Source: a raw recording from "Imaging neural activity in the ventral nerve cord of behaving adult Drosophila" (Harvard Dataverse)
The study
The authors open the dorsal thorax of adult flies to image nerve cord neurons by two-photon microscopy during limb movement. Moonwalker Ascending Neurons (MANs) project from nerve cord to brain; earlier work activated them artificially, but their natural activity was unknown.

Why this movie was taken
It is one of many trials collected to relate MAN activity to spontaneous behaviour; it was not chosen for its content. Left: x-z cross-section of the neck connective in a tethered female on a ball (MAN > GCaMP6s, tdTomato). Cyan is GCaMP6s (calcium), red is activity-independent tdTomato, white is both. Cyan rising relative to red reports calcium; shared shifts or changes suggest tissue motion, which is uncorrected. The line labels a dorsal and a ventral pair; spots are not individually identified and may include other axons. Scale 0.104 µm/px horizontally; vertical is depth, scale unknown. Right: infrared side view; computed yellow marks pixels that moved. It is black where video is missing (video covers 2.2-217.3 s). 300 frames, 0.727 s apart, each the mean of 2 scans, so steps and walking direction are not resolved. No air puff was detected.

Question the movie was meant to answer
Does calcium in MAN axons change with the fly's behaviour, and if so, in which axons and during which movements?

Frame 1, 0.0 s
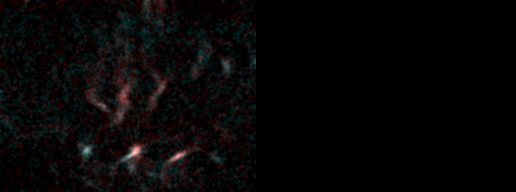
The neck connective is the cable linking the fly's brain to its ventral nerve cord, and here it is cut optically in cross-section, so axons running along it appear as small spots or short streaks. Moonwalker Ascending Neurons carry signals from the cord up to the brain, and may tell it what the body is doing or is about to do. When such an axon fires, calcium enters through voltage-gated channels and GCaMP6s brightens, then fades over a second or more, so brief bursts will be blurred and single spikes lost. tdTomato, which ignores calcium, shows where the axon is. The trial asks whether any axon's GCaMP rises relative to tdTomato when the fly moves spontaneously, and during which movements.

At the start, the labelled axons show no clear sign of strong activity. The two brightest profiles, low in the section, are dominated by tdTomato, as are the dimmer strands above them. A neighbouring spot and some faint profiles lean toward GCaMP, but this could be expression level or resting calcium; one frame gives no baseline. The bright pair may be MAN axons, though their identity is unconfirmed. Behaviour is unknown because video has not begun, so the fly cannot be assumed to be resting.

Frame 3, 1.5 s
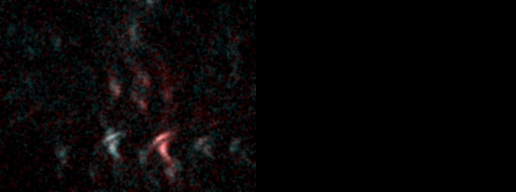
The connective is being displaced and its axons carried along with it, without a clear calcium response. Two neighbouring low profiles take on matching streaked shapes and shift together at nearly constant spacing, as expected if both axons ride on the same moving tissue while the section is scanned through depth. Their balance differs but holds steady: one keeps a GCaMP lean and the other stays tdTomato-dominated. That steadiness favours different expression or resting calcium over a burst in either one. The fainter axons above are also rearranged and stay mostly tdTomato-weighted.

This changes my earlier reading: the two bright tdTomato profiles at the start were probably one axon caught at two positions in the averaged scans, and the GCaMP-leaning spot was its partner. The two may be a MAN pair, though that is unconfirmed. Something is probably moving the neck or thorax, such as limb, neck or gut muscle, but without video I cannot say which, or whether the fly is walking.

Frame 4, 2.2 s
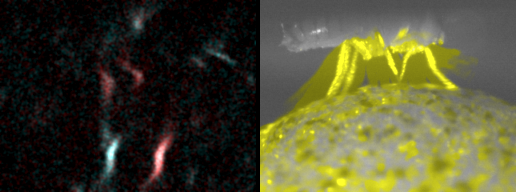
The fly is moving vigorously as the video begins. Legs at the front, middle and rear have swept wide arcs, and the ball's surface has turned beneath them, which together suggest walking rather than grooming, although single steps and direction are not resolved. This supports my guess that limb and thoracic muscles were shaking the connective, since its axons are again displaced and drawn into slanted streaks.

The low pair keeps its spacing and takes the same tilt. Both axons look brighter, but tdTomato brightens too, so a better-averaged position in the section explains this more simply than calcium entry. The left one still leans toward GCaMP and the right toward tdTomato. A GCaMP-leaning streak has sharpened higher up on the right; it could be activity or a faint axon carried into view.

The fly may have been walking all along, so without a resting baseline, sustained calcium elevation in the left axon cannot be excluded.

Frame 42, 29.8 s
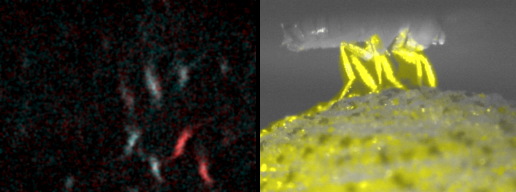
The upper axon pair stayed almost empty of calcium through some 20 seconds of sustained walking, and only now begins to fill. Apart from a brief approach to reporter balance near 5-6 s, around a short slowing, its GCaMP lay far below tdTomato while the legs swept widest and the ball spun fast. Walking of this kind therefore does not drive these axons. Now the fly has drawn its legs in beneath it and moves them through smaller arcs, and both upper axons reach balance within one frame although the ball is still turning. The connective has jumped, showing each low axon twice, but the upper profiles keep their own spacing, so a real rise is likelier than new axons moving into view. Gathering the legs to push against the ball is one possible trigger: MANs have been reported to be more active in pushing and backward walking than in forward walking [PMC10076225].

The low axons behaved differently. The left lost its strong GCaMP lean by about 10 s, drifted back to balance around 20 s and has leaned toward GCaMP again since 29.1 s; the right stayed tdTomato-dominated. Displacement alone should change both reporters together, so the brightening at 2.2 s probably included some real calcium elevation in the left axon.

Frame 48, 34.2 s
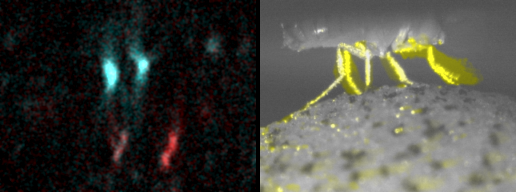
Calcium has risen sharply in the upper pair of axons, in two steps. The first began at 29.8 s, while the drawn-in legs were still moving, and carried both axons to roughly six times their walking GCaMP:tdTomato ratio as the fly came to a stop. It did not climb further while the legs and ball stayed still; GCaMP dimmed slightly there, but so did tdTomato, so calcium held nearly level. The second step came at 32.7 s, after the legs had begun to move again in small arcs, and has been held since, with the ball now slowing and a foreleg sweeping outward. tdTomato shows no matching rise, and the signal was strong even while the connective lay steady, so calcium entry explains this better than displacement.

The low pair did not join in: its right axon stayed tdTomato-dominated and its left lost its GCaMP lean. The two pairs, plausibly dorsal and ventral MANs, thus behave differently. The shared timing within the upper pair suggests common input. Both steps began during restrained leg movement rather than wide-sweeping walking or stillness, which again could reflect pushing or repositioning, though two steps cannot establish that link.

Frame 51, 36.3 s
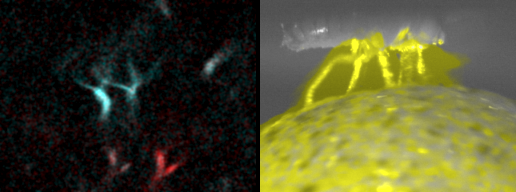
The upper pair probably kept elevated calcium as the fly went from near-stillness into vigorous leg movement, without a clear new rise at the transition. While most legs and the ball were still and only the outstretched foreleg moved, both upper axons stayed strongly GCaMP-rich. Continued firing or slow GCaMP6s decay could explain this, so the signal does not require whole-body movement at that moment.

All the visible legs then swept and the ball turned increasingly fast, as expected for walking. The connective was dragged with them, bending and splitting the axon profiles. The upper axons dimmed as they were smeared, and the left became bright again while the right stayed faint. Calcium may be declining on the right, but uneven sampling is at least as likely, because the low axons split too. These stay tdTomato-dominated, so the onset of walking evokes no clear response in the low pair. The far-right profile brightens in both reporters, which points to displacement.

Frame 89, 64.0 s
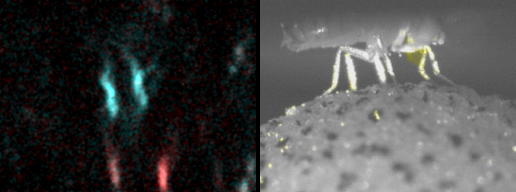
Calcium in the upper pair stayed high, collapsed and returned abruptly as the fly drew in its legs and stopped, so these axons are active in episodes that do not simply track walking. GCaMP climbed again from about 38 s and stayed at its highest while the fly kept moving until 46 s. That is long for the tail of a brief burst, so firing must have continued or recurred. It then drained over about eight seconds of wide-sweeping movement, and by 54.5 s both axons were plainly visible in tdTomato with little GCaMP. They were therefore still in the section, and calcium really had fallen although the legs kept moving.

The refill began at 55.3 s, with the legs gathered under the body and the ball still turning, and was nearly complete one frame later. Once the fly stood motionless at 56.7-57.4 s it rose no further and began to fall. This repeats the sequence at 29.8 s and ties the drive to the leg movements of stopping rather than to stillness. GCaMP climbed again with movement from about 60 s and is strong now, as the fly stands almost still.

The low left axon rose from 51 s while the upper pair was emptying and peaked at 55-57 s together with its refill, before fading. It therefore neither copies nor opposes the upper pair. Its partner stayed tdTomato-dominated.

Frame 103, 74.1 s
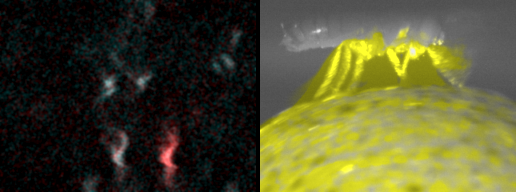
Calcium in the upper axon pair fell as the fly went from near-stillness into sustained, vigorous movement, with one recovery on the way. It was already slipping in the last moment of stance. Broad leg sweeps and fast ball rotation began by 65.4 s and displaced the connective, yet both axons stayed GCaMP-rich for a few scans, so calcium outlasted the onset. By about 69 s they were dim and near balance with tdTomato. GCaMP was strong again at 70.5-72 s, around an apparent brief slowing of the ball, and has since declined in both to balance as rotation quickened. Splitting and smearing affect brightness, but the repeated shift in GCaMP:tdTomato balance points to real calcium changes. Sustained fast walking again fails to hold this pair active; something briefer, perhaps a slowing or adjustment of the legs, probably renewed its firing.

The low left axon gained GCaMP at about 69-70 s, leaned toward it alongside the upper recovery, and is still near balance, while its partner, moved by the same tissue, stays tdTomato-dominated.

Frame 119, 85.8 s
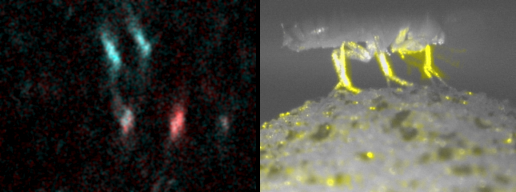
Calcium in the upper axon pair emptied out during sustained walking and surged as the fly gathered its legs to stop. By 76.3 s both profiles had lost most of their GCaMP, and they stayed tdTomato-dominated until 84.3 s while the legs swept widely and the ball turned fast. Because tdTomato kept them visible, this was low calcium, not axons leaving the section. The rise began at 85.1 s, with the legs drawn beneath the body but still moving and the ball still turning, and is strong now that the ball is nearly still. This is the same order as at 29.8 s and 55.3 s, so the drive probably belongs to the leg action that ends a walk, such as bracing or pushing, and not to the stance after it.

The connective also moved and stayed moved: from about 80 s all the labelled axons climbed together in the section and had not settled back by the halt. Both reporters moved equally, so this is a change in tissue position or tension, perhaps from neck, gut or postural muscle, or a slow shift of the preparation.

The low left axon stayed near reporter balance throughout the walk and the halt. Its partner, displaced by the same tissue, stays tdTomato-dominated.

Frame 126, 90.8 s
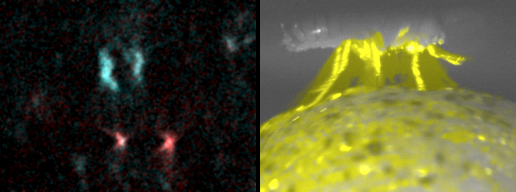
The upper axon pair kept its calcium high after the fly resumed vigorous movement, so the surge at the end of the last walk was not switched off by walking. Broad leg sweeps and ball rotation returned by 86.5 s, eased briefly around 88-88.7 s and then picked up again. Calcium sagged a little by 88.0 s, rose again at 88.7 s with the easing and has held for the next two seconds, although the right axon now looks paler. That is too long for GCaMP6s decay alone, so firing was renewed, probably around the brief slowing. Similar leg movement accompanied almost no GCaMP a few seconds before the halt, so this pair may reflect recent history, movement type or internal state more than walking itself.

The low left axon stayed near balance until about 90 s, then lost GCaMP and is now tdTomato-weighted, while its partner was tdTomato-dominated throughout. The connective kept distorting, and probably doubled an upper axon at 88.7 s, but displacement alone does not explain the change in reporter balance.

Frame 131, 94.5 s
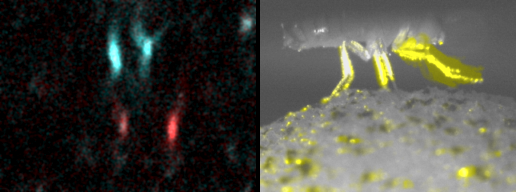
The upper axon pair renewed its calcium as the fly dropped from walking into a near-halt with leg repositioning. The ball slowed sharply by 91.6 s and the legs drew in and shifted by 92.3 s. Across 92.3-93.0 s GCaMP rose relative to tdTomato to one of its highest levels so far, even though both pairs were being doubled or smeared and so looked thinner. Drawn-in legs over a slowing ball also accompanied the surges at 29.8, 55.3 and 85.1 s. After a quieter moment the legs moved again, and now the body is almost still while what is probably a foreleg sweeps outward, much as at 34.2 s. Because GCaMP was high before this reach, the reach cannot have started it.

The connective shifted strongly sideways even with little ball rotation, so postural or neck muscles probably move it too.

Both low axons stay tdTomato-dominated, the left slightly paler, so this renewal belongs to the upper pair.

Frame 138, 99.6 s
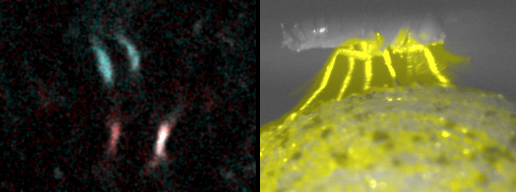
Calcium has probably risen in the low right axon as the fly broke from stillness into vigorous movement, its first clear gain since the opening seconds. The axon was almost purely tdTomato while the fly put its foreleg down and stood still until 97.4 s. All legs began sweeping at 98.1 s and the ball then turned fast. One of the axon's two doubled copies was paler at 98.8 s, and now its GCaMP nearly matches its bright tdTomato. The low left axon, displaced by the same tissue, stays tdTomato-weighted, so motion alone explains this poorly. It may signal the onset or vigour of movement, although the start at 36.3 s evoked no such response, and this is a single event.

The upper pair lost more than half its GCaMP during the foreleg sweep and quiet stance, before whole-body movement, and was near balance at 98.1 s. The smooth fall over about three seconds looks like indicator decay after firing stopped, so neither a foreleg reach nor stillness sustains this pair. A partial GCaMP return during the present movement suggests renewed firing.

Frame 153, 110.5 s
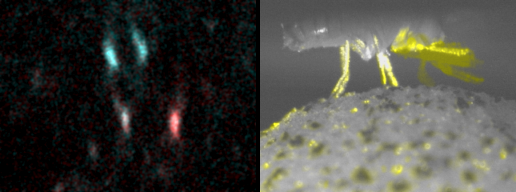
The upper axon pair drained again during sustained vigorous walking and refilled as the walk broke up. It was close to balance at 101 s, GCaMP-rich by 102.5 s as the fly slowed, and stayed so into the next burst of movement. From 105.4 to 108.3 s, with the legs sweeping wide and the ball fast, it fell steadily to balance. Unsmeared profiles show the same change, so it was a real fall and not displacement. It recovered at 109-109.8 s as leg movement became interrupted and more restrained, and is still high now that the ball is almost still and the forelegs sweep free of it, perhaps grooming. As near 80 s, fast continuous walking fails to sustain this pair.

The low right axon held its gain for about nine seconds. It dipped in near-stillness at 103.2 s, regained near-balance by 104.7 s, and stayed raised through fast walking until about 108 s before becoming tdTomato-dominated again. That is too long for a signal of onset alone, and fits a slower or movement-linked drive at least as well.

The low left axon reached balance at 101-102 s, weakened, and is near balance again as its partner fades. Because the shared tissue moves both, they probably receive different inputs.

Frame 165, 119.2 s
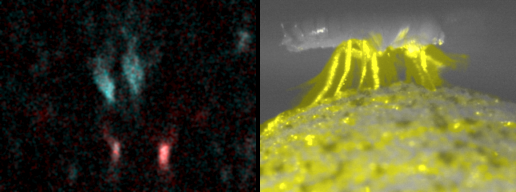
The upper axon pair fell silent, or nearly so, while the fly moved only its forelegs, then fired again as whole-body movement began. Its GCaMP faded from 110.5 s to below tdTomato balance by 113.4 s, although the forelegs were still sweeping, probably in grooming, over a motionless ball; a fall with a time constant of two to three seconds suits indicator decay after firing stopped. Both axons stayed tdTomato-weighted while the forelegs were lowered and the fly stood still at 116.3 s. The legs began to sweep at 117.0 s, GCaMP was returning one frame later, and it is now strong in both, so displacement is a poor explanation.

This resembles the fall and partial return around 99 s, so neither foreleg movement alone nor stance sustains this pair. Its rises, whether at halts or at starts, have begun while several legs were moving.

The low axons lost GCaMP together and now both look slightly paler. The right one's small gain again follows movement onset, but only modestly.

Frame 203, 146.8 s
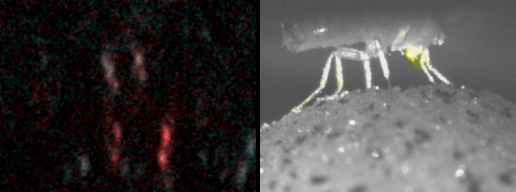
The upper axon pair held high calcium through roughly 20 seconds of interrupted movement, then emptied as the fly stood with little more than its forelegs moving. Both axons stayed GCaMP-rich through repeated starts, slowings and brief pauses, including one near 134 s, so firing must have continued or recurred. This contrasts with the unbroken fast walks before 29 s and near 80 s, when the pair was almost empty, and suggests that frequent changes or restrained stepping drive it. GCaMP was still strong at 142.4 s, just as the fly came to rest, but fell smoothly from then on and is now below tdTomato balance in the same stance. As at 113 s, it probably decayed once the drive ended.

The low left axon leaned toward GCaMP around 122 s, stayed near balance during movement until about 130 s, then lost it. The right rose briefly at 121-122 s and then stayed raised from about 131 s to 142.4 s, through walking, pauses and the final halt, before becoming tdTomato-dominated in stance. A gain this sustained argues against a signal of movement onset alone. The different timing of the two low axons again suggests separate inputs, although both are now low together.

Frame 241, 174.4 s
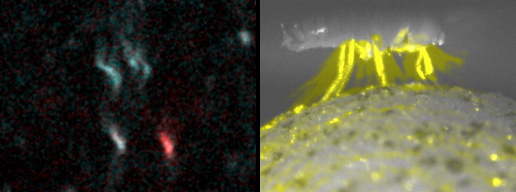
The upper axon pair filled, emptied and filled again, rising with movement and draining in stance. At 151.2 s both axons were tdTomato-dominated over a motionless ball while only the forelegs swept, after a small rise to balance around 148-149 s when the other legs briefly moved. The legs swept and the ball turned from 153.4 s, and both were GCaMP-rich by 156.3 s. The fly stood nearly still from 159 s, and calcium fell steadily: still GCaMP-rich at 160.6 s, both axons were tdTomato-weighted by 163.6 s. Renewed movement refilled them from 164.3 s. The sharpest gain came at 166.5-167.2 s as the legs folded beneath the body and the ball slowed, and calcium was highest at 170-172 s; both axons are now paler in wider-sweeping movement. As at 113-119 s, neither stance nor foreleg movement alone sustains this pair. Whole-body movement recruits it, but walking with low calcium around 80 s shows that movement is not sufficient.

The low right axon gained GCaMP from 152.7 s, around the start of movement, stayed raised until about 158 s, then became tdTomato-dominated although walking later resumed. Its left partner rose later, reached balance near 159-161 s, lost it, and is balanced again since a brief pause at 172.3 s. The two therefore probably have separate inputs.

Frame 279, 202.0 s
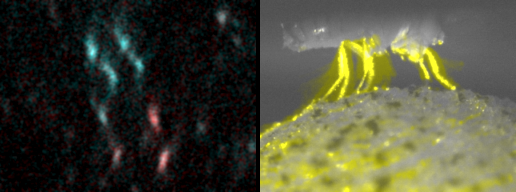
The upper axon pair drained in three successive stances and refilled each time the fly resumed whole-body movement. At 178.8 s, over a motionless ball with only the outstretched foreleg moving, both axons were tdTomato-weighted; by 183.2 s, after the legs swept and the ball turned, both were GCaMP-rich. They emptied again in stance by 188.2 s and were very bright at 192.6 s, after a jump at 191.2 s as the legs drew in during movement. The third fall was shorter: the fly stood still from 194 to 196.3 s and GCaMP slipped almost to balance by 197.0 s, then returned with renewed stepping and is strong now. Because tdTomato kept the axons visible while dim, displacement does not explain this. Falls at one steady pace in stance, and rises only with movement, fit firing that stops when the legs stop; low calcium during walking near 80 s still shows that movement is not sufficient.

The low left axon lost its balance in stillness and was balanced again at 192.6 s. Now one doubled copy leans toward GCaMP and the other toward tdTomato, so its calcium is uncertain, though probably rising. The right stayed tdTomato-dominated through the restarts, weakening the onset idea, and is only slightly paler since 201 s.

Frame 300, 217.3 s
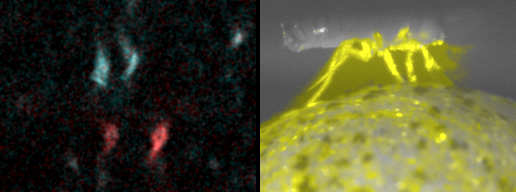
The upper axon pair emptied in stance and refilled as the fly broke into vigorous movement, the fourth such recruitment in about 40 seconds. GCaMP was still high but already falling at 204.9 s with the fly nearly still, then levelled off slightly above balance through renewed leg sweeps and ball rotation at 207-209 s, when the sweeps were wide and apparently drove it only weakly. In the next stance both axons became tdTomato-dominated by 215.1 s. The legs moved again at 215.9 s, and within two scans both were strongly GCaMP-rich. The low pair, moved by the same tissue, gained none, so this is calcium entry. Movement thus recruits this pair without fixing its level, perhaps because only some kinds of leg movement drive it.

The low left axon reached one of its highest GCaMP levels in stance at 204.9 s, so its mixed copies at 202.0 s probably caught a real rise in progress. It stayed near or above balance through walking, then emptied in stance. The low right had a smaller gain at about 202-204 s, faded, and showed none at the last restart, weakening the onset idea further. The left and right low axons therefore probably receive at least partly different inputs.

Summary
Labelled axons in the neck connective, plausibly Moonwalker Ascending Neurons (MANs), carry nerve cord signals to the brain. GCaMP6s reports their recent firing with lag, and tdTomato shows when axons are merely displaced.

The upper pair worked in shared episodes. It was nearly empty through walking from about 9 to 29 s, rose at 29.8 s as the legs drew in before a stop, and stayed high until about 46 s. It emptied by 54.5 s and refilled at 55.3-56 s, again as the legs gathered. It was low through walking at 76-84.3 s, surged from 85.1 s and was still high in walking at 90.8 s. It fell within walking by 108 s, recovered, drained during foreleg-only movement near 113 s, and stayed high through interrupted movement at 119-142 s. Later it drained in each long stance and refilled with whole-body movement, from about 154, 164, 181, 190.5, 197.7 and 216.6 s.

The low pair changed less. Its left axon drifted in and out of balance, highest near 55-57 s; its right was raised at about 99-108, 121-122, 131-142 and 153-158 s, and weakly near 202-204 s. Movement repeatedly bent or doubled the axons, and from about 80 s all of them shifted lastingly upward in the section.

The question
Answered in part. Calcium does change in the upper pair, clearly, because GCaMP rises against tdTomato while the low axons sharing the tissue do not (34.2, 119.2, 217.3 s). Stillness does not drive it: between motionless scans the ratio fell in 53 of 54 cases, with a time constant of about 3 s, and all its rises from low to high began with legs moving. Foreleg movement alone did not sustain it. Walking as such does not set it either. Allowing for decay, it gained most when the legs moved through smaller arcs, as at slowings and repositionings, and hardly at all during the widest, fastest sweeps. This agrees with reports that MANs are more active in pushing and backward walking than in forward walking [PMC10076225], but neither pushing force nor direction is resolved here. The low axons gave smaller changes with no dependable behavioural link. Axon identity and what precedes what within a frame remain unresolved.

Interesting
The upper axons rise and fall almost as one (correlation 0.97), whereas the low two are nearly unrelated (0.1). The upper pair may share input or be coupled. Confidence in the synchrony is high, since the upper pairs of two other flies behave alike, and moderate for the low difference, given dim GCaMP and smearing. Silencing candidate inputs would test the cause.

Similar-looking walking accompanied opposite upper-pair calcium before and after 85.8 s, and three surges began with legs drawn in beneath the body (29.8, 55.3, 85.1 s). The axons may report bracing or pushing on the ball, or a change of direction. In a few slow moments with high or rising calcium the ball could be followed, and it shifted either way, so direction alone may not explain it. Confidence in the contrast is high, in its meaning low. Ball tracking with faster imaging and leg-force measurement could separate these.

The connective shifted strongly near 92-93 s with little ball rotation, and for good after about 80 s. Neck, postural or gut muscles may strain it, or the preparation may have slipped. Confidence is high for the shifts and low for the source. Filming the neck, proboscis and abdomen alongside tdTomato displacement would help identify it.

